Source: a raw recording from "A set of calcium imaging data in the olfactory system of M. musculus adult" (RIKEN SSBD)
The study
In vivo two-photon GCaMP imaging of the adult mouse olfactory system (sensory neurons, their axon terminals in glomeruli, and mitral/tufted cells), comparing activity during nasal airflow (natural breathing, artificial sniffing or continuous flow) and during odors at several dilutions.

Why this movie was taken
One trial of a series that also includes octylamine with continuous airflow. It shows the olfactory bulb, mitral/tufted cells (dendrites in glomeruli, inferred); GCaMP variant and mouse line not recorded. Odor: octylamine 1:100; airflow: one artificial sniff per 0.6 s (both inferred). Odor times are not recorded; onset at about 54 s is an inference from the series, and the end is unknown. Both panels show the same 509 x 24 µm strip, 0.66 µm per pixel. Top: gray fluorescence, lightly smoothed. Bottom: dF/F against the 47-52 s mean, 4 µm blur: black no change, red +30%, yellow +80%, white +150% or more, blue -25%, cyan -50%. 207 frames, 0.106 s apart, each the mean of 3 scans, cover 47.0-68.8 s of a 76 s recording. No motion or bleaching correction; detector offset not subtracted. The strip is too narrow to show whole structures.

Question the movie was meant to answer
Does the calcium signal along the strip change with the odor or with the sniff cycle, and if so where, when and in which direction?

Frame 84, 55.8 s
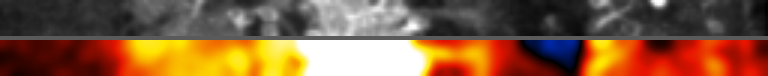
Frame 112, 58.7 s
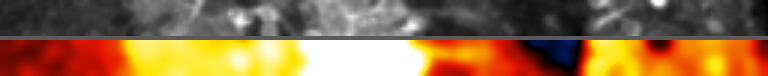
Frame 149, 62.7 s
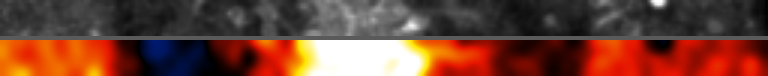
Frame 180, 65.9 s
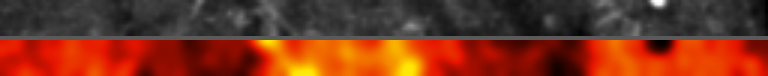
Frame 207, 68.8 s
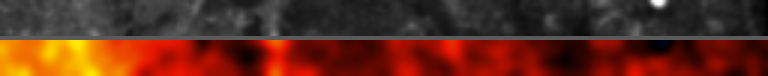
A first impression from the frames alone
Airflow response strengthens over seconds after odor, in the glomerulus that stopped responding during odor. Seen: before odor the end territory cycles by only about ±6%. After offset it cycles well above baseline, and its signal builds from about 61.9 s to a maximum near 67.5 s, ending at about +30 to +65%. Both trough and peak rise. Notes report the stronger response in the other periodic trial and its absence with continuous airflow. Inference: lifted presynaptic inhibition or odor-primed mechanosensory drive could leave a short memory of the odor in the airflow response. Slow focus drift could add to the raised trough, but would not easily create a larger cycle.

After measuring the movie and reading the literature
Airflow rhythm larger after odor in one glomerulus
In both of the two recordings with artificial sniffs, one glomerulus-like patch of a mouse olfactory bulb swings more with each sniff after an odor than before it, but the swing does not grow with time, and in one of the two recordings the change can be explained by a brighter resting level.

What could not be tested comes first: there is no no-odor trial with periodic sniffs, no odor or airflow trace, and no drug. Nothing here tests a mechanism, and the sample is one patch in two periodic trials.

Mitral and tufted cell dendrites follow nasal airflow without odor. The claim is that in the leftmost glomerulus-like patch octylamine makes this rhythm stronger, increasingly so over seconds.

A larger unscaled swing is seen in 2 of 2 periodic trials: 0.121±0.011 before and 0.356±0.050 after in this movie, 0.230±0.015 and 0.312±0.044 in the other. Of post-odor sniffs, 13 of 13 and 11 of 13 exceed every pre-odor sniff. The next patch keeps its old swing, and removing plausible spill-over from it leaves the increase.

Several measurements go against the claim. The swing does not grow in either trial; it is flat or falls, significantly once scaled. What builds to 67.5 s is the resting level, and part of that looks unspecific, since the dark gap between patches rises too, also with continuous airflow. Scaled to resting level, the gain is clear in this movie but in the second trial it is lost late (p = 0.12) and reverses when more background is subtracted; in this movie too, strong background subtraction leaves little late gain (0.559 to 0.614). The true detector offset is unknown. The two trials begin twofold apart, a difference as large as the effect. The patch did not stop responding during odor, and in this movie its swing had already about doubled then, after spill-over correction, which a pure release at offset does not explain. The right-hand patch changes in opposite directions in the two trials. Timing shifts between patches are large, but shared by several patches.

Averaging three scans per frame is the same throughout and cannot make a before/after difference. Sniff-locked motion was not found, though the patch's fine texture changed, so a local focus change remains possible.

The likeliest account is an OFF-type aftereffect, about 40%. Leftover octylamine carried in by each sniff is nearly as likely, about 35%: the spatial pattern of the rhythm points to it in one trial and against it in the other.

The nearest paper opened, PMC13066794, already reports lasting, inverted post-odor activity in mitral/tufted glomerular dendrites. What would be new is a change in the response to odor-free sniffs, which I did not find in print; the likely source paper could not be read. I rate it a tentative new case of a known aftereffect.

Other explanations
1) Residual octylamine carried in by each sniff at low, falling concentration. About 35%.
For: the patch gives a large first-sniff burst; in main its post-odor pattern resembles odor onset more than the pre-odor rhythm (0.84 versus 0.69); the third territory fires again at about 62-63 s in three of four trials, though a rebound would too.
Against: Oca_24 gives the reverse (0.78 onset, 0.85 pre-odor); under continuous flow the patch dips first and reaches only +0.11 to +0.15; little decay over 7 s.

2) Change of resting fluorescence or focus scaling the cycle. About 10%.
For: Oca_24 scaling results and the effect of background subtraction in main; the dark gap rises +0.29 and +0.15 in periodic and +0.20 and +0.16 in continuous trials at 66-69 s; end-patch texture changed.
Against: early post-odor scaled swing is still above pre-odor in main for every offset tried.

3) Spill-over from neighbours or neuropil. About 5% for the post-odor change: removing 0.2 of the second territory's swing leaves 0.062 to 0.322-0.337 in main and 0.164 to 0.279-0.293 in Oca_24.

4) Spontaneous drift in state or airflow. About 10%: pre-odor swing differs twofold between the two trials (0.121, 0.230), as large as the effect; against it, the pre-odor swing is stable within each trial.

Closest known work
PMC13066794 (passages opened): nearest. Two-photon imaging of mitral/tufted glomerular dendrites, awake mice, 5 s odors; OFF responses are anticorrelated with ON responses, persist after odor and are attributed to release of inhibition. Same: compartment, odor length, lasting after-activity. Differs: passive odor in awake mice without controlled nasal airflow; the passages read do not measure a sniff-locked swing before and after odor. Left as new: only a larger swing to controlled, nominally odor-free sniffs in one patch, two trials.

PMC3578271 (passages opened): OFF calcium responses of juxtaglomerular neurons. Differs: interneurons, transient, no airflow cycle.

PMC4585128 (passages opened): 30 s odor lowers later odor responses for minutes. Differs: opposite sign, tests odor.

PMC13116878 (passages opened): basal glomerular activity driven partly by airflow. Differs: no sniff cycle after a short odor.

PMC7378796 (passages opened): sniff-locking of sensory and projection neurons; nothing on post-odor gain in the passages read.

PMC3027679 (abstract opening only): nasal flow rate reshapes bulbar odor responses.

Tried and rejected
Growth of the cycle: rejected in 2 of 2 trials.
Silence during odor: rejected in 2 of 2, also after spill-over correction.
Lag as a private effect of the end patch: rejected. The second territory's lag behind the end patch grows from 35 to 107 ms and 32 to 104 ms, but the right territory's lag grows even more, 94 to 289 and 60 to 280 ms (in main the last window wraps to -288, equal to 312), so several patches shift in timing, and which one moves against the airflow is unknown.
Common gain of the whole strip: rejected, second territory unchanged.
Motion locked to sniffs: none at 0.03 µm. Saturation: none in this patch.
Spatial-map test for residual odor: control worked (second territory r 0.98-0.99) but the two trials disagree in the end patch; undecided.
Absolute phase: unusable, period error too large (inference).
Averaging and excerpting: each frame is the mean of 3 scans, giving about 5.7 frames per sniff, the same before and after odor, so averaging lowers swings but cannot create a before/after difference; no projection is involved. Gray is smoothed with unknown black level, and the detector offset is not subtracted, so scaled values depend on offset. The excerpt ends at 68.8 of 76 s, so recovery cannot be seen.
First registration script failed, rerun as a check.

